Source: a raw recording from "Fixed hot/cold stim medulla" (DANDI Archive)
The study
The authors ask how neurons of the medulla represent hot and cold, imaging live larval zebrafish while the water flowing past them is warmed and cooled.

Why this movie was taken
It is one of many; hindbrain planes were recorded one after another, each with its own run of the same temperature sequence. This is plane index 15 of fish 62 (5 days post fertilisation, nac -/-; Elavl3-H2B:GCaMP6s), not chosen for its content. The indicator is in neuronal nuclei: each small spot is a nucleus, brighter when its neuron is active. One grey panel, 171 frames, each a 6.3 s average, 0-1068 s; 0.893 µm per pixel. Approximate temperatures (°C): 24.5 to 34 s; down to 20.4 by 85 s; 23.8 by 114 s; 28.1 by 172 s; 31.1 by 229 s, near 30.8 to 316 s; down to 20.6 by 426 s, 19.2 by 507 s; 25.0 by 633 s; 29.7 by 668 s, near 30.2 to 744 s; down to 24.2 by 882 s, 19.3 by 977 s; 26.0 by 1018 s, about 25-26 to the end. Smoothed, fixed contrast, gamma 0.75; no motion or bleaching correction. Averaging hides fast events; focus may drift; speckle is noise; orientation may be rotated or mirrored; neighbouring regions may be included.

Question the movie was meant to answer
Does nuclear fluorescence in this plane change with water temperature, and if so where and when?

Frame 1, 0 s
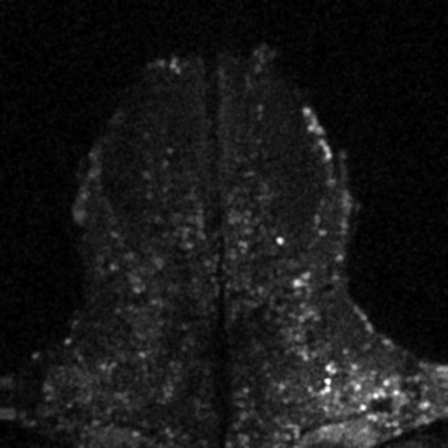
This is the hindbrain of a living 5-day zebrafish larva, including the medulla, cut in one optical plane with neighbouring tissue possibly included. Two halves flank a dark, nucleus-poor midline. Neuronal nuclei are scattered medially and crowded toward the flared end, while the rounded lobes contain large dim areas, probably neuropil, whose axons and dendrites a nuclear indicator leaves unlabelled.

In larval zebrafish, skin-innervating sensory neurons, including those of the trigeminal ganglion, detect warming and cooling and excite hindbrain circuits that help adjust swimming. When a neuron fires, calcium enters and reaches its nucleus, where H2B-GCaMP6s brightens and then fades over seconds. The experiment will cool, warm and cool the water again, asking which neurons follow heat, cold or the change itself. A response that recurs in the second cycle would be the stronger evidence.

At about 24.5 °C, before the first cooling, most nuclei are dim. A few are bright: a solitary one within one half, a row along that half's outer edge, and a cluster in its flared lateral part. The opposite half is dimmer, perhaps from a tilted plane or uneven expression. One frame cannot separate spontaneous firing from high indicator content, so these nuclei are only a baseline.

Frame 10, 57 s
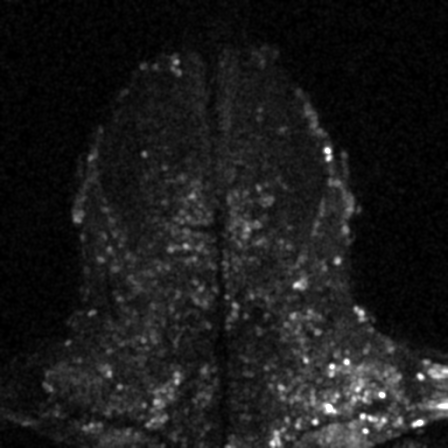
Cooling has begun, to roughly 22-23 °C, and this plane shows no broad cold response so far, only a few neurons that may be changing. The largest difference from the first frame arose before cooling: by 13 s the solitary bright nucleus had gone and nuclei along the outer edge and in both halves were replaced together. That points to a slightly different depth of tissue rather than many neurons switching firing, so the 13-25 s pattern is the better pre-cooling baseline, correcting the earlier note.

From then on most of the same nuclei persist. In the brighter flared part, one nucleus is moderate at 19-25 s but clearly brighter from 38 s through 57 s, and a pair at the nearby outer edge brightens by 57 s. Sustained calcium from cold-driven input would fit, but so would spontaneous firing or residual drift. Whether they fade on rewarming will help decide.

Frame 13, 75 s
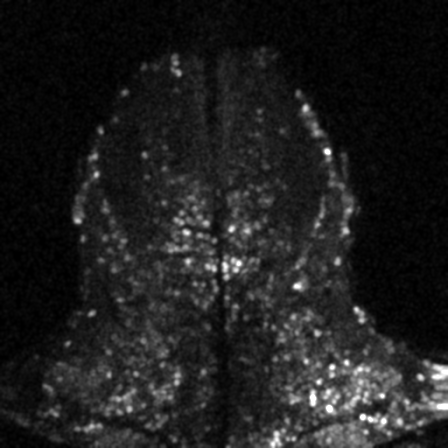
Neurons flanking the midline and in both flared parts have probably become active together as the water nears its coldest, about 21 °C, giving this plane its first clear candidate cold response. The midline group, stronger in the brighter half, is faint at 57 s, brighter by 69 s and at 75 s two to three times its 57 s signal; several of these nuclei can be followed in place, which favours calcium entry over new cells moving into view. Medial rows nearby also brighten, and the two flared parts gain about 20-30% over the same 18 s. Near the flared part, a nucleus or close pair rises more gently.

Cold-driven sensory input converging on both sides could recruit these groups, but a swim bout or a spontaneous burst would look similar. Some depth shift may contribute, because nuclei along both outer edges sharpen at 75 s. The edge pair noted earlier keeps climbing, which strengthens its case as a cold response.

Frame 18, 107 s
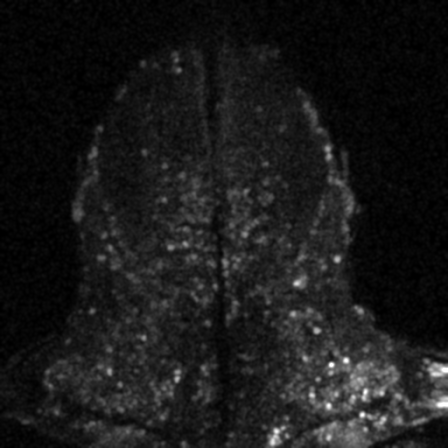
The neurons flanking the midline probably stayed active through the coldest water and quietened on rewarming, but not smoothly. The group is bright at 75-88 s, as the water reaches about 20.4 °C, dims at 94 s, recovers at 101 s with rewarming under way, and is faint by 107 s at about 23 °C. The medial rows fade broadly in step. Loss of cold-driven input would fit the overall fall, while the rebound suggests bursts, perhaps tied to swimming, or tissue moving in and out of focus rather than a steady readout of temperature.

Other cold candidates quieten too. Both flared parts are back near their pre-cooling signal by 107 s, and the concave-edge pair, brightest at 82 s, has lost about two thirds of its brightness. The nucleus or pair near the flared part has lost about a quarter, while two nuclei within that part stay bright. Some blurring along both outer edges suggests a depth shift adds to the fall, so one cycle cannot settle its cause. The second cooling will test these groups better.

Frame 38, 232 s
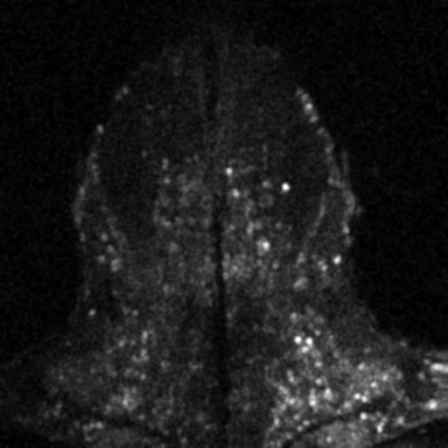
This plane shows no broad heat response as the water warms to about 28 °C, and the cold candidates stay quiet. From 113 to 214 s most of the same nuclei can be followed. The midline group is mostly faint, the concave-edge pair fades into the background, and the nucleus or pair near the flared part sinks to about half its cold peak. One nucleus near the brighter half's outer edge does the reverse, brightening by about 60% from 101 to 188 s and holding. Such opposite courses argue against bleaching alone.

At 132 s, in steady water near 24 °C, neurons around the midline and in both flared parts brighten together for about one 6 s frame, a brief burst that a swim could explain. A small group beside the midline in the dimmer half flickers separately.

By 232 s, near 31 °C, bright nuclei appear in the brighter half: a solitary one, already up at 220 s, a medial few and a tight trio in the flared part, with a diffuse glow around the midline group. Heat-driven firing is possible, but the solitary nucleus also flashed at 132 s, and both outer edges change while the outline stays put, so the focus has probably moved to partly different cells. The new pattern needs its own baseline.

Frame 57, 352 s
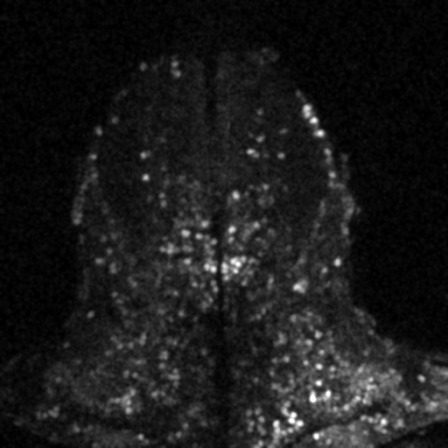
Neurons flanking the midline have probably become more active in steady heat, and remain so as the water starts to cool, which a simple cold response would not do. Their signal is two to three times higher at 270 s, near 31 °C, than at 214 s. It begins as a diffuse glow in the brighter half, dips at 283 s, and is as strong again at 346-352 s, when separate nuclei stand out on both sides and the water is near 28 °C. Heat could drive the rise and the start of cooling could prolong it, although a new depth contributes.

The solitary nucleus, the flared-part trio and several medial nuclei of the brighter half stay bright, unevenly, until 270 s. They drop together at 276 s, and most return by 308-314 s. A burst ending would fit, but so would tissue moving between depths, since the surrounding pattern changes too.

By 333 s another depth has come into view, and the trio has gone. One flared-part nucleus is very bright at 333-339 s, near 29 °C, and dims by 352 s. Many other nuclei persist from 333 to 352 s, so the late midline activity is not just an exchange of cells.

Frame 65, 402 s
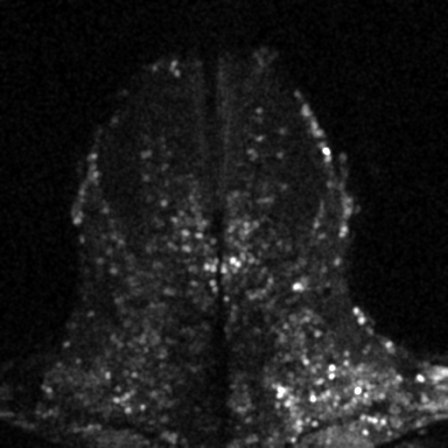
The midline group does not strengthen as the water falls to about 23 °C, which weakens my suggestion that the start of cooling sustains it. Its core stays active on both sides, but its signal slips by about a sixth from 352 to 402 s while scattered nuclei in the rounded lobes fade. Waning heat-linked activity or adaptation could do this, as could slow drift in depth.

Other cells brighten during cooling. The nucleus or close pair near the flared part, which rose in the first cooling and sank in the warmth, gains about a third, making it the better candidate for a repeated cold response. The concave-edge pair, also bright in the first cooling, climbs about fourfold from 352 s, and a few flared-part nuclei emerge at 383-396 s and persist. The single edge nucleus that brightened during warming now dims by more than a third. Cold-driven calcium would fit the rises, and neighbours changing in opposite directions rule out a uniform change of focus, but a tilted or local depth shift could still do it. Fading on rewarming would favour activity.

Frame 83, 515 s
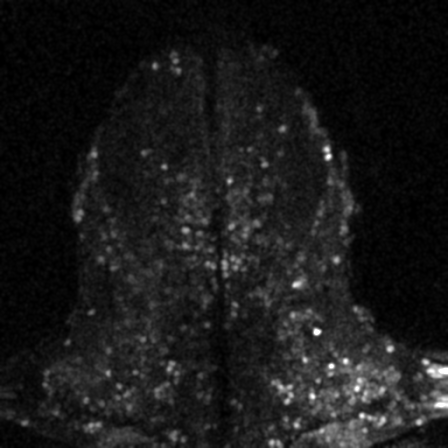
Neurons of both flared parts probably become active together as the water approaches 20.6 °C, the best candidate yet for a response on both sides to falling temperature. Their signal climbs from about 402 s, peaks at 421-440 s, and by 459 s has lost more than half of that rise although the water remains cold. The concave-edge pair peaks with them, then halves by 478 s. The pattern of nuclei outside the flared parts hardly changes over this transient, so calcium probably explains both the rise and the fall, as an adapting cold input or a response to cooling itself would produce. The flared parts also brightened in the first cooling. Bursts tied to swimming could still contribute.

One flared-part nucleus, modest until 452 s, becomes very bright by 459 s and stays so through 515 s. It was almost as bright near 339 s in 29 °C water, so deep cold is not required. The midline group fluctuates and jumps at 503 s with the medial rows, near 19 °C, then dims with much of the plane by 515 s as rewarming begins, so it does not simply report cold. The nucleus or pair near the flared part slips by about a fifth from 452 s but stays well above its level in the warmth.

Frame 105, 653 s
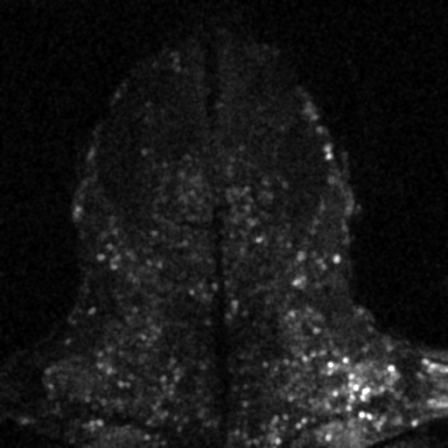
One flared-part neuron in the brighter half probably falls quiet as the cold lifts. Its nucleus, very bright near 19 °C, is dimmer by 540 s, near 22 °C, and faint by 578-584 s, near 24 °C, recovering only slightly by 653 s. Its earlier brightness in warm water still counts against simple cold coding. The nucleus or pair beside the flared part also loses more than a third between 515 and 540 s, repeating its fall in the first rewarming, and the concave-edge pair sinks into the background. The single concave-edge nucleus holds steady and then brightens by 653 s. These differing courses argue against uniform defocus, though part of the plane has shifted.

The midline group flickers as it quietens: partly bright at 540 s, faint at 553 s, flaring at 559 s and faint again by 578 s. Nuclei that had been bright in the earlier heat flash with it at 559 s, as some did at 132 s, so a brief shared burst, perhaps with a swim, fits better than temperature.

By 653 s, near 28 °C, several flared-part nuclei brighten after the water's fast warming. They include cells that were bright in the cold, an edge pair also reappears and the medial rows dim, so a depth shift is likelier than heat-driven firing.

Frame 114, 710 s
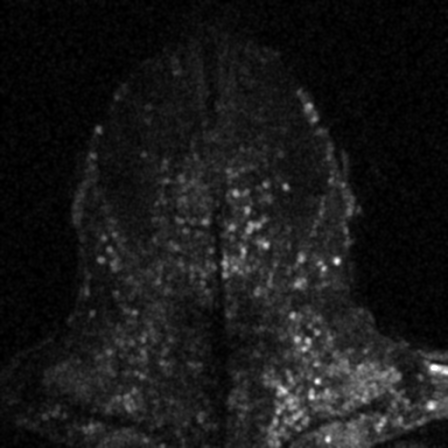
Neurons beside the midline and in the flared part of the brighter half probably become active again in steady heat near 30 °C, in the same places as in the first heat, this plane's first candidate for a recurring heat response. A few medial nuclei brighten by 672 s, dim at 679 s and recover by 691 s. The solitary nucleus returns by 697 s, and the midline group about doubles from 685 to 710 s, less in the opposite half. The flared-part trio is bright at 691-697 s, gone at 704 s and bright again at 710 s. Bursts, perhaps tied to swimming, on top of a heat-linked drive would fit this stop-start course. Some of these nuclei also flashed at 24 °C, so heat is not their only trigger, and tissue returning to the depth it held in the first heat could bring the same cells back into view.

The flared-part nuclei bright at 653 s have mostly gone by 666 s as the water warms further, and an outer-edge pair vanishes with them, which a depth shift explains better than heat-driven firing. The single concave-edge nucleus stays bright, above its level in the cold.

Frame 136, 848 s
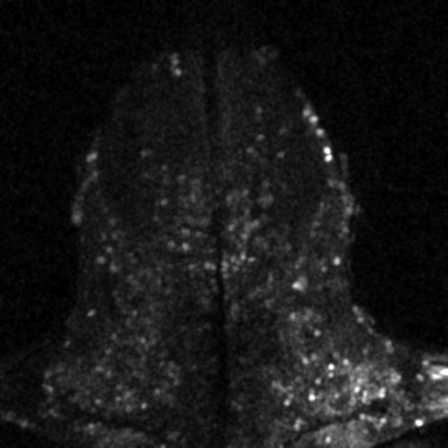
Neurons flanking the midline keep strengthening in steady heat and stay bright as cooling starts, as after the first heat, so their activity probably builds in warmth rather than being triggered by falling temperature. A diffuse patch in the brighter half at 729-735 s, near 30 °C, resolves into nuclei by 754 s and a bright row on both sides by 779 s. The row persists at 804 s, weakens by 823 s and is faint by 848 s, near 25 °C. The solitary nucleus and the flared-part trio, bright again at 716-729 s, fade by 741 s, and lobe nuclei appear later, so a new depth contributes to the sharper row. The fade is better evidence of waning activity, since many of the row's nuclei stay in place. Because this group was also bright near 20 °C, it cannot be a pure heat response.

The nucleus or pair beside the flared part brightens for a third time, by about two thirds from 704 to 779 s, and holds through 848 s. It has now risen in all three coolings and fallen in both rewarmings, so a link to cold is plausible, although this rise began before the water cooled. The concave-edge pair begins to climb again by 829 s.

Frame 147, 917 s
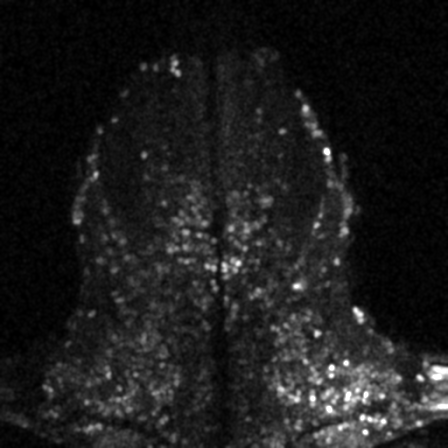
Neurons flanking the midline and in both flared parts probably become active together as the water falls to about 21 °C, the third cooling in which the flared parts have brightened. The midline group and medial rows are faint at 892 s, flicker at 898 s, rise at 911 s and strengthen at 917 s, with several row nuclei still in place. Both flared parts step up at 917 s, much as they did by 75 s in the first cooling and 421 s in the second. Shared input triggered once the water is cold enough would fit, as would a cold-evoked swim.

Depth may have shifted a little, since new nuclei appear along the dimmer half's outer edge at 917 s. The concave-edge pair, however, climbs steadily from 898 s, as in both earlier coolings, which suits rising calcium better than a jump in focus. The nucleus or pair beside the flared part and two bright flared-part nuclei persist, arguing against wholesale refocusing; the former strengthens only slightly over this last step, so it does not simply scale with cold. A patch beside the midline near the flared end shows only briefly at 905 s, more like a burst or depth wobble than a thermal response.

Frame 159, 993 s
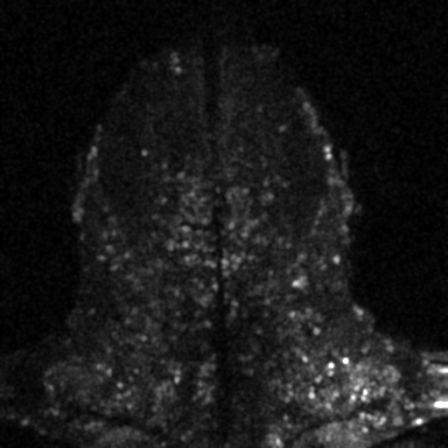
Neurons in both flared parts and the medial rows probably stay active through the deepest cold, then lose much of their signal just as rewarming begins. The flared parts peak at about 936 s and stay raised to 980 s, as the water falls to about 19.3 °C. A signal lasting a minute fits continuing cold-driven input better than a single swim, and outlasts the flared parts' transient in the second cooling. It does not grow with cold, however. The midline group is less steady: it sinks nearly to its pre-cooling level at 949 s, recovers by 968 s and holds to 986 s, as recurrent bursts would produce.

By 993 s, near 21 °C, the flared parts are close to their level before this response, and the nucleus or pair beside them has begun to fall, as withdrawal of cold-driven input would predict. The dimmer half's outer-edge nuclei fade too, and a patch beside the midline near that half's flared end appears, so a depth shift may add to the drop, and tissue that moves with temperature could mimic part of a cold response. The concave-edge pair fades from 949 s, still in the cold, as a response to falling temperature or an adapting one would. Two bright flared-part nuclei persist this early in rewarming.

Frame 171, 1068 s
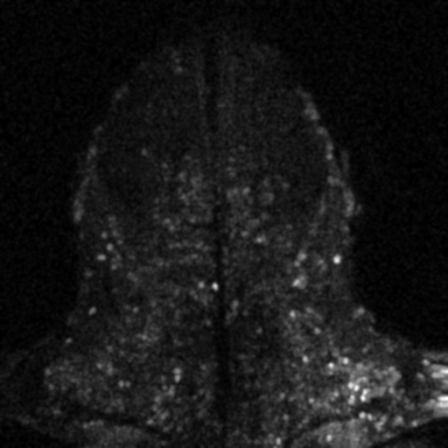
Neurons flanking the midline and in both flared parts probably stay quiet once the water is back at 25-26 °C. The midline group and medial rows weaken further by 1018-1030 s on both sides and remain faint to the end, as withdrawal of cold-driven input would predict, with bleaching perhaps lowering the floor. The nucleus or pair beside the flared part drops by about a quarter by 1005 s, its third fall on rewarming, and the concave-edge pair has faded into the background. The single concave-edge nucleus again does the opposite, brightening by about a third.

Other neurons behave less like thermometers. A few beside the midline in the brighter half, where nuclei were bright in heat, flash at 1012-1018 s and another at 1030-1037 s, in milder water. A dimmer-half nucleus at the midline is bright at 1068 s, as it had been briefly around 126, 207 and 647 s, suggesting spontaneous bursts. The two bright flared-part nuclei dim by 1005 s but remain visible, so a partial cold contribution is possible.

Overall, flared-part activity recurs in every cooling, and midline, medial and trio cells of the brighter half brighten in both heats. Depth also returns with temperature, so coding by single cells remains unproven.

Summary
Larval zebrafish thermoregulate by adjusting swim rate and turning (PMC12151342), probably through hindbrain circuits driven by thermosensory neurons. Firing raises nuclear calcium, which brightens H2B-GCaMP6s. Here the clearest change is a rise in both flared parts in all three coolings: at 75-88 s, at 421-440 s, fading while the water was still cold, and at 917-980 s, ending as rewarming began. Medial rows joined in. The concave-edge pair and the nucleus or pair beside the flared part also brightened in every cooling and dimmed on rewarming; a single concave-edge nucleus was dimmest late in the second cooling and brightened in warming.

Neurons flanking the midline were less selective. They flared in the cold at 75-88, 503 and 917-986 s, but also built up in both steady heats, from about 232 s and 697 s, and stayed bright into early cooling. A solitary nucleus, medial nuclei and a flared-part trio in the brighter half were bright in both heats, unevenly. Brief bursts at 132 and 559 s, near 24 °C, recruited some of the same cells. The depth in focus shifted and tended to return with temperature, so cells came and went.

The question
Yes for groups of neurons, less surely for single cells. Fluorescence in the flared parts rises in each cooling, by roughly 20-50%. In the second it rose and fell while nuclei elsewhere kept nearly the same pattern, which favours activity over focus. The same three cold peaks, within about 25 s, occur in three other planes of this fish and in one plane of a second fish. The response looks like falling temperature or adapting cold: it faded by 459 s in the second cooling but lasted a minute in the third. Heat is answered by the midline group, about doubled or more in both heats here and raised in the two nearest planes, but not clearly in the deeper-set comparison plane or the second fish. The bright single cells of both heats are weaker evidence, because the tissue also returned to a similar depth: the trio resembles a pattern that appears in the adjacent plane shortly after leaving this one. Swimming was not recorded here. Separating cold, falling temperature, heat and swimming needs motion-checked traces from tracked nuclei.

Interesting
1. Both flared parts respond together in each cooling but fade early only in the second. They may share a cold input that adapts, or follow the rate of cooling. I am fairly sure of the rise, unsure of the cause. Steps to fixed cold at different rates, with volumetric imaging and tail recording, would test this.

2. Midline neurons are active in heat and again in bursts in the cold. They may belong to a swim-related network that either extreme recruits. I am moderately sure of both, unsure of the cause. Fast imaging with tail recording would test whether bursts follow swims or temperature.

3. One flared-part nucleus is very bright at 459-515 s in the cold and faint by 578 s, but was nearly as bright at 333-339 s near 29 °C, and only moderate in the third cooling. It is probably not a simple cold cell; occasional sustained firing or small depth changes could explain it. Confidence in its cause is low. A stable red nuclear label over many coolings would test this.

